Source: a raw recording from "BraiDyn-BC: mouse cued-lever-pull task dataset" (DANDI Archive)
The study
25 water-restricted, head-fixed mice learned over 15 sessions to pull a lever with the right forelimb within 1 s of a tone and hold it for a water drop, during wide-field imaging of the dorsal cortex. The collection was made to relate cortex-wide activity to movement and learning.

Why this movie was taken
One of many sessions, not chosen for its content: training day 5, awake female VG1-GC#99 (VGluT1-Cre::Ai162, 133 days). GCaMP6s in excitatory neurons reports population calcium, not single cells, through intact skull. Left panel: blue-excited fluorescence, fixed contrast. Right panel: blue minus violet dF/F (reduces blood-flow signals; some remain on vessels), relative to each pixel's 25th percentile in this clip, -8.5% (black) to +27% (white). Olfactory bulbs top, visual cortex bottom, left hemisphere left. 59.4 s excerpt, 199 frames, each averaging 9 raw frames (about 0.3 s), so faster events are blurred. No spatial scale. Tone with successful pull 3.8 s; water 4.0 s. Lever-pull bouts: 4.0-12.5, 14.8-15.2, 16.3-17.8, 19.4, 21.6-22.3, 25.5-28.7, 29.8-31.6, 34.3-35.3, 37.5-37.9, 40.1-40.3, 42.4-43.0, 44.7-45.9, 48.1-50.5, 53.4-55.0, 57.4-59.2 s; lick contacts occur around most of them. Load-sensor body movement peaks at 26-28 s.

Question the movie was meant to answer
Does activity across the dorsal cortex change around the tone, pulls, licking and body movement, and if so where and when?

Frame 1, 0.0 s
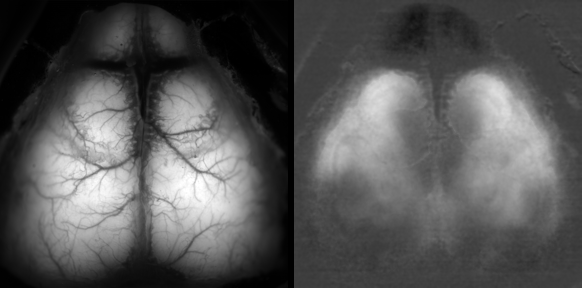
The dorsal cortex of an awake mouse lies under intact skull, its two hemispheres separated by the midline sinus, with the olfactory bulbs in front. VGluT1-expressing excitatory neurons carry GCaMP6s, which brightens when firing lets calcium in; each point pools many cell bodies and their processes. Frontal motor areas help prepare and drive forelimb and tongue movements, somatosensory areas receive touch and body feedback, and visual and retrosplenial areas lie behind. Callosal and thalamic loops tie these regions together, so behaviour often engages both hemispheres even when one limb acts. The experiment asks how tone, right-forelimb pull, licking and body movement recruit this network partway through learning.

The cortex is already active almost 4 s before the tone. Calcium is about 20% above reference on both sides in lateral frontal motor cortex and high along the lateral sensorimotor belt, while medial motor cortex reaches half of that or less and most visual cortex sits at its low reference. Activity also reaches further back laterally in the right hemisphere, so the symmetry is incomplete. The bulbs sit below reference, perhaps partly from residual blood signal. No pull is listed yet; licking, small face or body movements, or slowly decaying calcium from earlier activity could explain this state.

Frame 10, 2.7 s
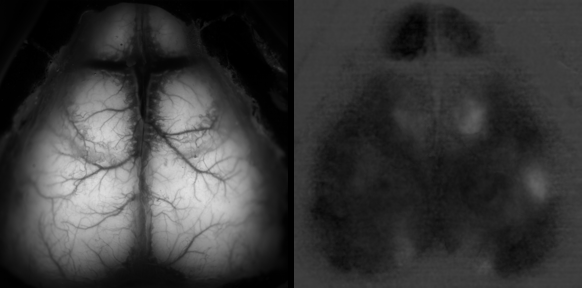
The cortex winds down from one broad bilateral event towards a quiet state before the tone, with one brief rebound. Calcium moves back from frontal motor cortex into what is probably limb and trunk somatosensory cortex by 0.6-0.9 s, falls to near reference by 1.8 s, rises again weakly across both hemispheres at 2.1 s, mostly in limb areas, and then fades. This order would fit movement followed by body feedback, though no pull is listed here and GCaMP6s decay slows the apparent fall.

A different network then activates: at 2.4 s one lateral and one medial frontal patch light up in the right hemisphere, with a weaker frontal partner on the left. Both right patches lie where calcium stayed low during the first event, so they are not its leftover. Their positions suggest barrel cortex and whisker motor cortex, which are known to be reciprocally connected; a left-whisker movement or touch, or spontaneous activity, could drive them. By 2.7 s they are fading while most surrounding cortex falls below reference. The transient midline signal follows vessels and is probably residual blood or motion.

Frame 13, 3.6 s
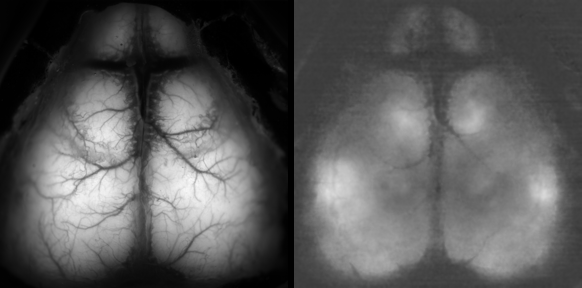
The putative whisker network becomes bilateral before the tone, then widespread cortical activation joins it. The right barrel and medial frontal patches, which dimmed at 2.7 s along with the whole cortex, strengthen again at 3.0 s as weak left partners appear, and by 3.3 s the left barrel patch matches or exceeds the right. Bilateral whisking could drive this, with callosal and thalamic input helping recruit the left side, but the frames cannot separate these.

Posterior cortex, including visual areas, starts rising at 3.0 s while anterolateral cortex sinks further. By 3.6 s calcium is up almost everywhere, the left lateral focus spreads backward and inward, and central limb and trunk somatosensory cortex lags. An arousal or facial-movement burst is plausible. Because the rise begins about 0.8 s early, the tone cannot have started it, though the last frame's averaging window may touch tone onset. The bulbs' simultaneous jump suggests some shared residual blood or motion signal.

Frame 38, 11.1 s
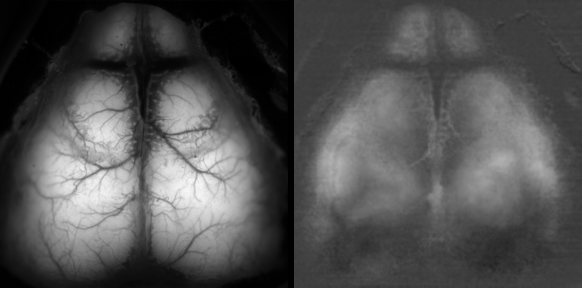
The cortex swaps its whisker pattern for a movement and feedback pattern once the pull begins and water arrives. Visual cortex peaks first, at 4.2-4.8 s. By 4.8 s the putative whisker motor and barrel areas have dropped, while lateral frontal, central somatosensory and far-posterior visual cortex are high on both sides. Reaching, licking and arousal probably all contribute; tone and water are too close together to separate.

The frontal and visual parts fade by 7.2 s, but activity persists in probable limb somatosensory cortex and in a lateral patch beside the suppressed barrel area, perhaps face or mouth cortex driven by licking. Sustained activity through this long bout suggests continuing limb and posture feedback. The whisker areas return briefly on both sides at 7.8-8.1 s while limb cortex stays high, so the two patterns can overlap. The left limb focus is compact and medial, perhaps hindlimb; the right one reaches into likely forelimb cortex and surges at 9.3-10.5 s. A right-limb pull alone should favour the left hemisphere, so left-limb bracing or movement is plausible.

By 11.1 s, before the bout ends, these foci weaken and visual cortex dips below reference on the right. The bulbs' rise to 8.7-9.9 s could reflect sniffing or residual blood signal.

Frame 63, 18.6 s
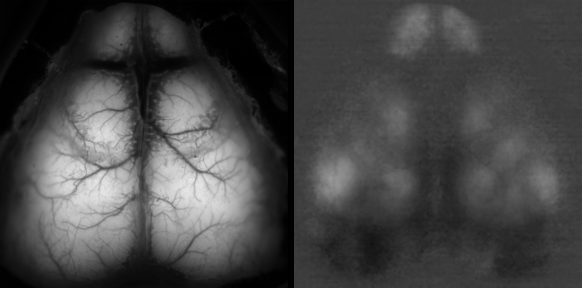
The cortex repeatedly recruits its limb-feedback network around pulls, with no tone listed here, so the cue is not needed for this pattern. The first long bout leaves lateral frontal and central cortex active at 12.3 s; by 13.5 s, in the pause, calcium is below reference across frontal and lateral areas. At 14.1 s, as licking resumes and 0.7 s before the next pull, the putative whisker motor and barrel areas light up strongly in both hemispheres, with a band beside the posterior midline, probably retrosplenial. The short pulls at 15.0 and 17.4 s then coincide with strong bilateral limb somatosensory activity, while barrel and medial frontal cortex stay relatively low. Limb feedback, bracing and licking probably all contribute, which would explain why a right-forelimb pull engages both sides.

Around the 16.3 s pull onset, visual cortex and probable hindlimb foci lead while frontal and barrel areas are low, perhaps reflecting arousal or postural adjustment.

By 18.6 s, between pulls, the putative whisker pair returns in both hemispheres as limb activity fades and visual cortex dips. Its recurrence supports a distinct network that often alternates with the pull pattern. The bulbs remain raised, which would fit sniffing coupled to whisking, though neither is measured here.

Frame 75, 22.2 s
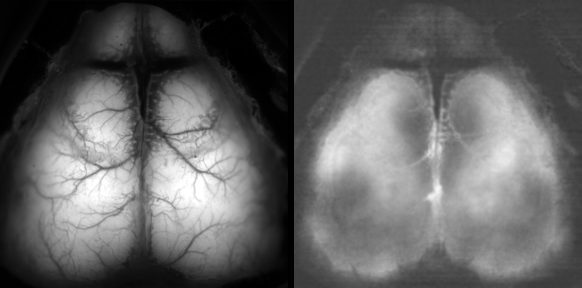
The cortex switches between quiet and movement states, with two strong bilateral activations tracking the pulls at 19.4 and 21.6 s. The whisker pattern collapses by 19.2 s, leaving most of the cortex below reference just before the first pull. At 19.5 s lateral frontal motor cortex jumps to more than 20% on both sides while hindlimb cortex is barely above reference, as a motor drive ahead of feedback would do. By 19.8 s the frontal signal is falling as limb and lateral sensorimotor cortex catch up, and most of the cortex is quiet by 20.4 s. A fall this fast is steep for GCaMP6s, so residual blood signal may add to it.

At the second pull's onset, anterior frontal cortex and the putative barrel areas activate together. By 22.2 s, lateral frontal and limb somatosensory cortex surge, with a strong focus in likely right forelimb cortex, while barrel and medial frontal areas lag. Movement drive and whisking giving way to limb and mouth feedback would fit; licking and bracing probably contribute.

The bulbs stay bright at 19.2 s, then fade to near reference by 21.0 s and recover little as the cortex surges. They therefore do not simply share one global signal. The bright midline vessels probably reflect residual blood or motion.

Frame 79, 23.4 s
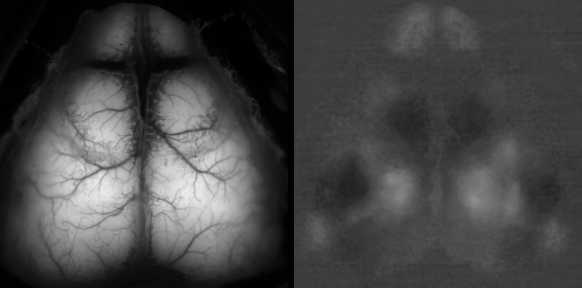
The cortex winds down after the pull ends at 22.3 s, and its limb-feedback areas outlast its motor areas. Activity in probable right forelimb cortex stays strong at 22.5 s, while the more medial, probable hindlimb and trunk foci sharpen on both sides, standing out most at 22.8 s. Frontal and lateral sensorimotor cortex meanwhile fade, nearing reference by 23.4 s. A drive to move giving way to feedback as the mouse releases the lever and resettles its posture would fit, although slow GCaMP6s decay could also prolong the strongest foci.

The putative barrel and medial frontal areas fall below reference together, again acting as a pair; suppression or simply less whisking could explain this. Small posterolateral patches persist on both sides, perhaps in auditory or higher visual cortex.

The bulbs brighten through 23.1 s as the cortex fades, trailing the cortical peak by somewhat over half a second; sniffing, or a slower response to the same movement, could do this. The midline sinus, bright across its full width at 22.2 s, returns to the level of nearby cortex within 0.3 s. A brief loss of sinus blood, or the brain shifting against the skull during effort, fits better than sideways motion, which would brighten one edge and darken the other.

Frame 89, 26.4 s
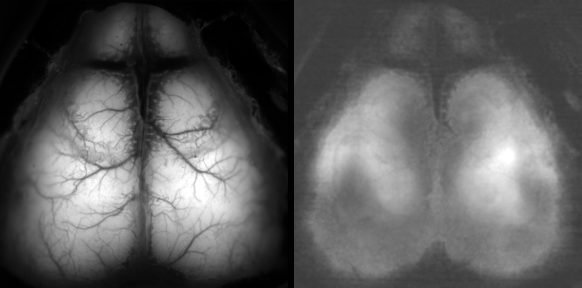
The cortex runs its whole sequence around one pull: quiet, whisker network, brief global activation, then movement and feedback. At 24.0 s, between pulls, calcium falls far below reference, deepest in lateral sensorimotor cortex. Frontal cortex on both sides rises first, by 24.3 s, and by 24.9 s the putative whisker motor and barrel areas form a clear symmetric pair while limb and visual cortex stay low. This precedes the 25.5 s pull, so whisking, alertness or movement preparation could drive it.

At pull onset the pair fades and posterior cortex rises, then nearly all cortex by 25.8 s, as arousal might produce; the bright midline vessels warn of added motion or blood signal. By 26.4 s, as body movement nears its peak, sensorimotor cortex dominates, strongest in right forelimb cortex, which fits whole-body effort and left-limb bracing.

The bulbs are below reference at the whisker peak, weakening my suggestion that their brightening reflects sniffing coupled to whisking.

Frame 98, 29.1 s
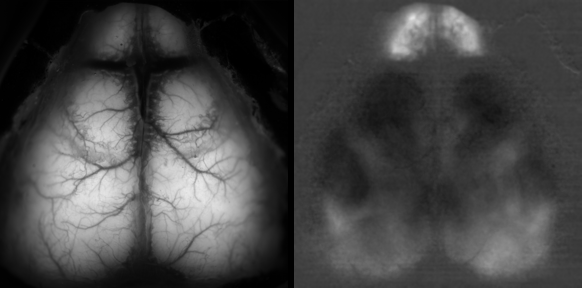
The cortex shifts from limb feedback to a posterior pattern while the lever is still being pulled. Limb somatosensory cortex peaks at 26.4-26.7 s and then fades with frontal motor cortex, and frontal areas are at or near reference by 27.6 s, about 1 s before release. Limb-area calcium therefore does not simply follow the pulled lever; starting or changing a movement may drive it more than holding. Body movement is above average throughout, but is known only as 2 s averages, too coarse to time its peak against this fade. Forelimb cortex of the right hemisphere fades last.

Posterolateral patches sharpen on both sides by 27.3-27.6 s, probably auditory or higher visual cortex, and right visual cortex leads by 28.2-28.8 s. Movement sounds, visual input or arousal could contribute. A small medial frontal focus, clearer on the right, persists while barrel cortex is low, so these areas are not always coupled. After release at 28.7 s, frontal and barrel areas fall below reference.

The bulbs surge by 27.0 s and stay high as the cortex quiets. Their patchy signal could reflect sniff-driven mitral and tufted cell activity, although residual blood signal remains possible.

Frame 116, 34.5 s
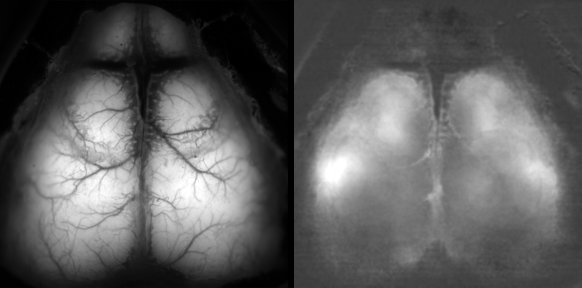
The cortex repeats its cycle of pull, quiet and whisker network, then starts the next pull with that network still engaged. Just after the 29.8 s pull begins, calcium rises broadly. By 30.9 s it concentrates in limb and trunk somatosensory cortex on both sides while barrel and medial frontal areas stay low, again fitting limb and posture feedback. This has largely faded by 31.2 s, before release at 31.6 s, and rebounds weakly at 31.8 s, perhaps as the limb returns. By 32.7 s frontal and lateral sensorimotor cortex lie far below reference, as at 24.0 s.

Medial frontal cortex recovers first, at 33.0-33.3 s, with barrel cortex following; by 33.9 s the putative whisker motor and barrel areas are strong in both hemispheres, with limb and visual cortex low, 0.4 s before the next pull. Whisking, alertness or preparation could drive this. At 34.5 s they remain intense as activity spreads through sensorimotor cortex, so pull onset does not always suppress the pair. The left barrel focus is strongest, which right-whisker or face contact could explain.

The bulbs rise with the first pull to 30.6 s, then fade, and are low at the whisker peak, further weakening sniff-whisk coupling. Midline vessels brighten near both pull onsets, probably from blood or brain displacement during effort.

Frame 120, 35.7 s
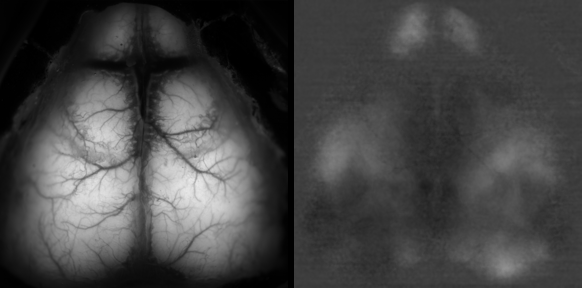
The cortex moves from its whisker-and-movement pattern to limb feedback within this one-second pull, then quiets around release at 35.3 s. At 34.8 s the medial frontal foci merge into broad bilateral frontal and lateral sensorimotor activity, and posterior cortex rises briefly, as an arousal component might produce. By 35.1 s frontal calcium is already falling while limb and trunk somatosensory cortex stands out, its hindlimb and trunk part more strongly on the right, which again fits left-limb bracing. By 35.7 s frontal and medial cortex are near or below reference. What remains lies mainly beside the barrel areas, in probable face and forelimb cortex; licking or postural feedback could sustain it.

Right visual cortex rises only in the last frame, after release, resembling its lead at 28.2-28.8 s. The bulbs climb to a peak at 35.4 s, more than half a second after the cortex peaks, then begin to ease. They trail the cortex here rather than moving independently of it; sniffing that accompanies the movement or a slower shared signal could explain the delay.

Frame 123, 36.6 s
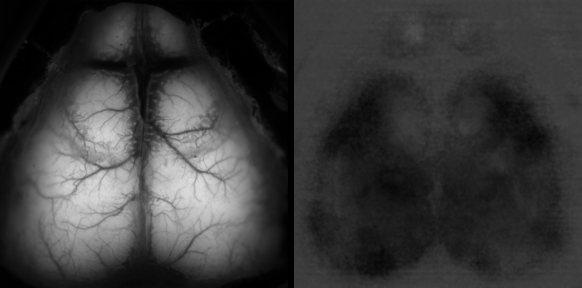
The cortex drops into its between-pull quiet state after release, then the whisker areas begin to recover, most clearly medial frontal cortex. By 36.0 s calcium is below reference over most of both hemispheres, and by 36.3 s the trough is deep in frontal and lateral sensorimotor cortex, as at 24.0 and 32.7 s. Falling movement drive and feedback, with GCaMP6s decay, would fit; blood volume rising after the pull could exaggerate the dip if incompletely corrected. Probable forelimb cortex and visual cortex in the right hemisphere fade last, so the late visual rise was brief.

By 36.6 s the medial frontal foci, probably whisker motor cortex, climb back toward reference on both sides by some 4% while limb cortex stays low. Barrel cortex regains about 3% without forming a clear focus. This could be an early step toward the whisker network, 0.9 s before the next pull.

The bulbs dim after the cortex has fallen. This recurring lag fits separate sniff-related drive, but also a delayed blood signal.

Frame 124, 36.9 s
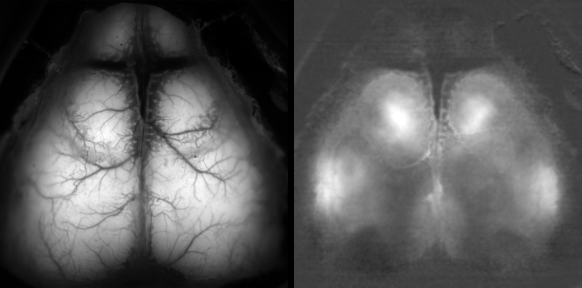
The cortex ignites its whisker network about 0.6 s before the next pull, so the partial recovery at 36.6 s does look like its first step. Within one frame, the putative whisker motor areas jump from near reference to among the strongest signals on both sides, highest on the left. Far lateral foci, probably in barrel cortex, rise with them. Both areas had already begun recovering together and both jump within the same 0.3 s, so no lead can be resolved. A motor command to whisk with whisker feedback close behind, or a shared thalamic or arousal input to both areas, would fit.

Central limb cortex climbs only modestly above reference and lateral visual cortex stays near it, so this is not the global activation seen at some pull onsets. A band beside the posterior midline also rises, probably retrosplenial cortex, which could reflect alertness. The midline vessels brighten a little, as they do when movements start, but the broad foci are too large and too far from them to be explained that way. The bulbs stay close to reference, again without sniff-whisk coupling.

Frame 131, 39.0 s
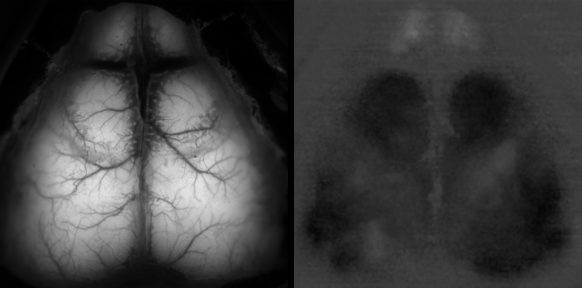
The cortex passes from its whisker network to limb feedback around the 37.5 s pull, then quiets within about a second of release. At 37.2 s the medial frontal and far-lateral foci are already fading as probable forelimb cortex lights up in the right hemisphere, just before the listed onset. The left limb may brace, or both limbs reach, before the lever moves enough to register. Activity then extends medially into probable hindlimb and trunk cortex, and by 37.8 s limb cortex and anterolateral, probably face and mouth, cortex peak on both sides while barrel cortex stays low. Posture and licking probably contribute.

Frontal cortex falls first, and limb areas persist to 38.4 s. A brief left posterior patch, probably visual cortex, rises at 38.7 s, so late visual activity is not just a right-hemisphere feature. By 39.0 s frontal and lateral cortex are deep below reference.

The bulbs rise from 37.2 s, one frame after the whisker network ignited, peak at 37.8-38.1 s and outlast the cortex. They again trail the cortex by several tenths of a second, which either movement-related sniffing or a delayed blood signal could produce.

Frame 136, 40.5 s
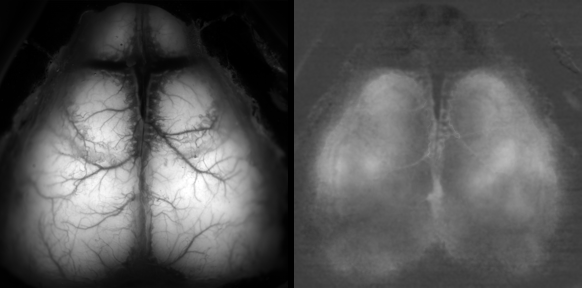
The cortex sinks into one of its deepest quiet states, then switches to motor activation and limb feedback around the brief 40.1 s pull. By 39.3-39.6 s calcium is far below reference across most of frontal, limb and lateral cortex. A medial frontal strip and posteromedial cortex are relatively spared, and at 39.9 s recovery spreads outward from there and includes left visual cortex, while lateral cortex stays low. No whisker pair forms just before this pull, so that network is not a required prelude.

Around the pull, frontal motor cortex jumps within one frame on both sides, with a left lateral focus probably in or near barrel cortex. The left frontal signal is only slightly ahead, 15% against 13%, too little to show a command specific to the right forelimb. By 40.5 s, after release, frontal activity eases as limb somatosensory foci strengthen, broadest on the right, and visual cortex rises. Motor drive giving way to bilateral feedback is plausible; bright vessels warn of some added blood or displacement signal.

The bulbs fall below reference before the cortical surge and have only returned to about reference by 40.5 s, so they do not rise in step with the cortex.

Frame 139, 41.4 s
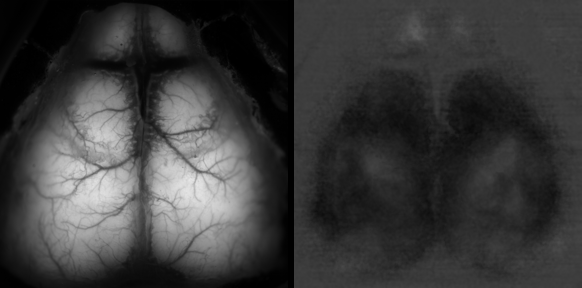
The cortex finishes its limb-feedback phase after the brief pull, then drops into quiet. Probable limb somatosensory cortex peaks at 40.8 s, half a second after release: a compact focus on the left, and on the right a longer band that probably spans forelimb to hindlimb cortex. Limb return, postural resettling and licking could sustain feedback after so short a pull, though slow GCaMP6s kinetics also delay the peak. Midline vessels have mostly dimmed by then, so a movement-linked vessel signal does not explain these foci.

Medial frontal cortex falls below reference first, by 41.1 s, while limb cortex and a weak right posterior patch, probably visual, persist. By 41.4 s nearly all cortex is low, deepest in frontal and lateral areas, with only faint limb foci left. So fast a collapse suggests that incompletely corrected blood signal adds to falling activity.

The bulbs rise slightly above reference as the cortex fades, patchily and more on the left, a few tenths of a second behind it, as a delayed response or movement-related sniffing would produce.

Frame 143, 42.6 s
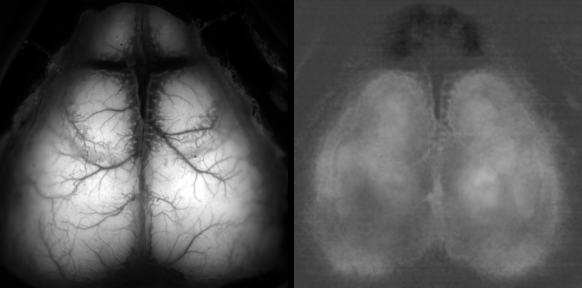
The cortex bottoms out, recovers from the midline outward, then activates almost everywhere as the 42.4 s pull begins. By 41.7 s the quiet state includes visual cortex as well as limb and lateral areas. Reduced arousal could produce so broad a trough, with residual blood signal deepening it.

By 42.0 s medial and posterior cortex are recovering while lateral sensorimotor cortex stays deeply low, as before the 40.1 s pull. Medial frontal cortex rises above reference on both sides by 42.3 s without barrel partners. Movement preparation would fit, although that frame's averaging may touch pull onset.

By 42.6 s, frontal, limb and far-posterior visual cortex are high on both sides, strongest in probable hindlimb or trunk cortex of the right hemisphere, consistent with left-sided postural bracing. Arousal may add the widespread component; the vessels brighten only a little.

The bulbs sink slightly further until 42.3 s, after the cortex has begun to recover, as a delayed follower would; they do not share one synchronous signal with it.

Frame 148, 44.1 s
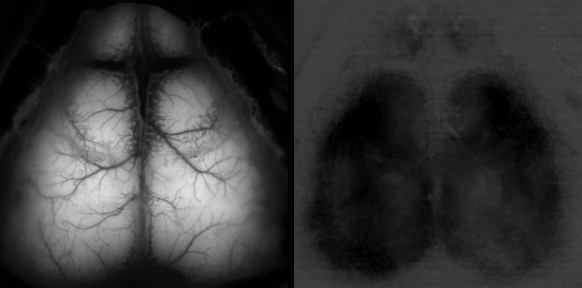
The cortex passes from broad activation to bilateral limb feedback, then falls quiet about a second after release. By 42.9 s, as the pull ends, calcium peaks along a continuous band on each side from probable hindlimb and trunk to forelimb and face cortex, strongest in the right hemisphere. Barrel cortex stays low inside this surround. The vessel edges have faded, so motion does not explain the peak.

Frontal cortex fades first, by 43.2 s, and the forelimb part of the band follows. The medial hindlimb and trunk foci outlast it to 43.5 s, as might happen if the mouse resettles its posture after the forelimb moves. Narrow strips behind barrel cortex also persist on both sides; their shape favours higher visual or posterior parietal cortex over auditory cortex. Right visual cortex again fades late.

By 44.1 s nearly all cortex is far below reference, deepest in anterolateral areas; residual blood signal may exaggerate this. The bulbs brighten from 43.2 to 43.8 s, then dim during this final drop, a briefer lag than before.

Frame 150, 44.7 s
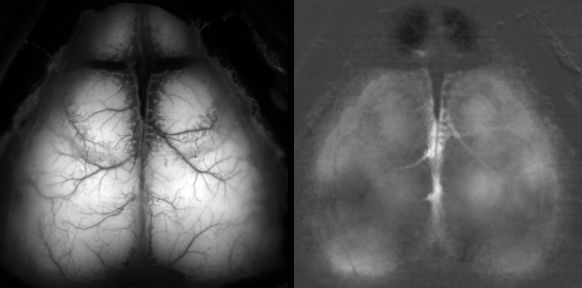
The cortex wakes from its deep quiet state through posterior and limb areas, then activates broadly as the 44.7 s pull begins. By 44.4 s, calcium reaches or slightly exceeds reference in far-posterior visual cortex and in a compact, probable hindlimb or trunk focus in the right hemisphere. Frontal and lateral sensorimotor cortex still lie far below it. This repeats the order before the 16.3 s pull and differs from the medial frontal recoveries at 36.6 and 42.3 s, so pulls have no single prelude. Arousal, visual input or early postural adjustment could drive it.

By 44.7 s, frontal cortex has jumped on both sides, fitting movement drive. Left visual cortex and the right limb focus remain prominent, and a right lateral patch, perhaps face or barrel cortex, joins while the left barrel region lags. The midline sinus brightens strongly across its full width, as brief emptying of its blood or brain displacement during effort would do, and the same change may inflate the general rise. The bulbs reach their low at 44.4 s, a frame after the cortical trough, and are still below reference as the cortex surges.

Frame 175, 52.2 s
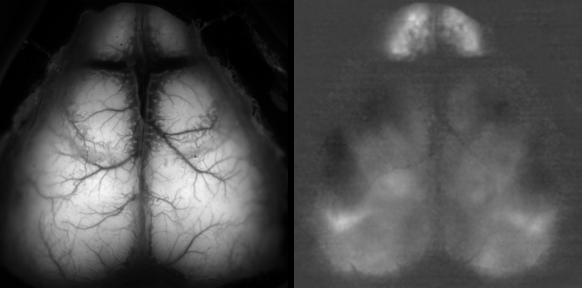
The cortex runs the movement-to-feedback sequence through two pulls, but settles differently after each. As the first pull ends at 45.9 s, limb, face and visual areas are strong on both sides while barrel and medial frontal cortex stay low. By 46.8-47.1 s most areas are below reference except a visual patch in each hemisphere, so the quiet state can spare visual cortex; continuing visual input could explain this.

Lateral frontal cortex rises on both sides at 47.4 s, 0.7 s before the next pull and before limb areas, and by 48.0 s, as that pull starts, medial frontal and barrel areas join it, the putative whisker pair. Movement preparation and whisking would fit. Probable hindlimb and trunk foci dominate by 49.8 s, the left one most sharply, so right-hemisphere dominance is not fixed. At release, 50.4-50.7 s, visual cortex surges on both sides, matching the limb foci, which outlast it.

After a dip at 51.6 s, activity recovers without a listed pull, and by 52.2 s narrow strips behind barrel cortex stand out on both sides, probably higher visual or posterior parietal cortex, perhaps combining visual and body signals. The bulbs, low from 46.8 to 48.3 s, are now brightest, perhaps from sniffing.

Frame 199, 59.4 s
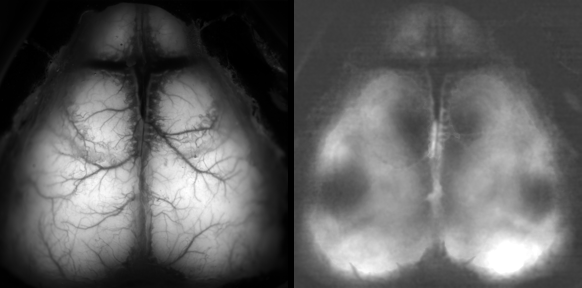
The cortex completes two more cycles of movement, feedback and quiet, then ends in a strong visual state. Lateral frontal motor cortex is already active on both sides at 53.1 s, just before the 53.4 s pull, while limb areas are still low, fitting movement drive before feedback. By 54.6-54.9 s, limb and anterolateral, probable face and mouth cortex dominate. Weak remnants outlast release at 55.8 s, when medial frontal and barrel areas are low.

The putative whisker network returns in both hemispheres by 57.0 s, 0.4 s before the next pull, with left visual cortex also active. The pull again brings widespread limb and face activity by 58.2 s. Visual cortex surges on both sides by 58.8 s, while the lever is still being pulled, and stays high through release to 59.4 s, strongest on the right, while barrel and medial frontal areas fall low. Visual input or arousal could contribute. The midline sinus brightens strongly around the pull and again near release, so blood or displacement signal may add to the general level.

The bulbs are modestly raised during both cortical peaks, so their separation from cortex is not absolute. With one tone, these recurring patterns relate to movement better than to the cue.

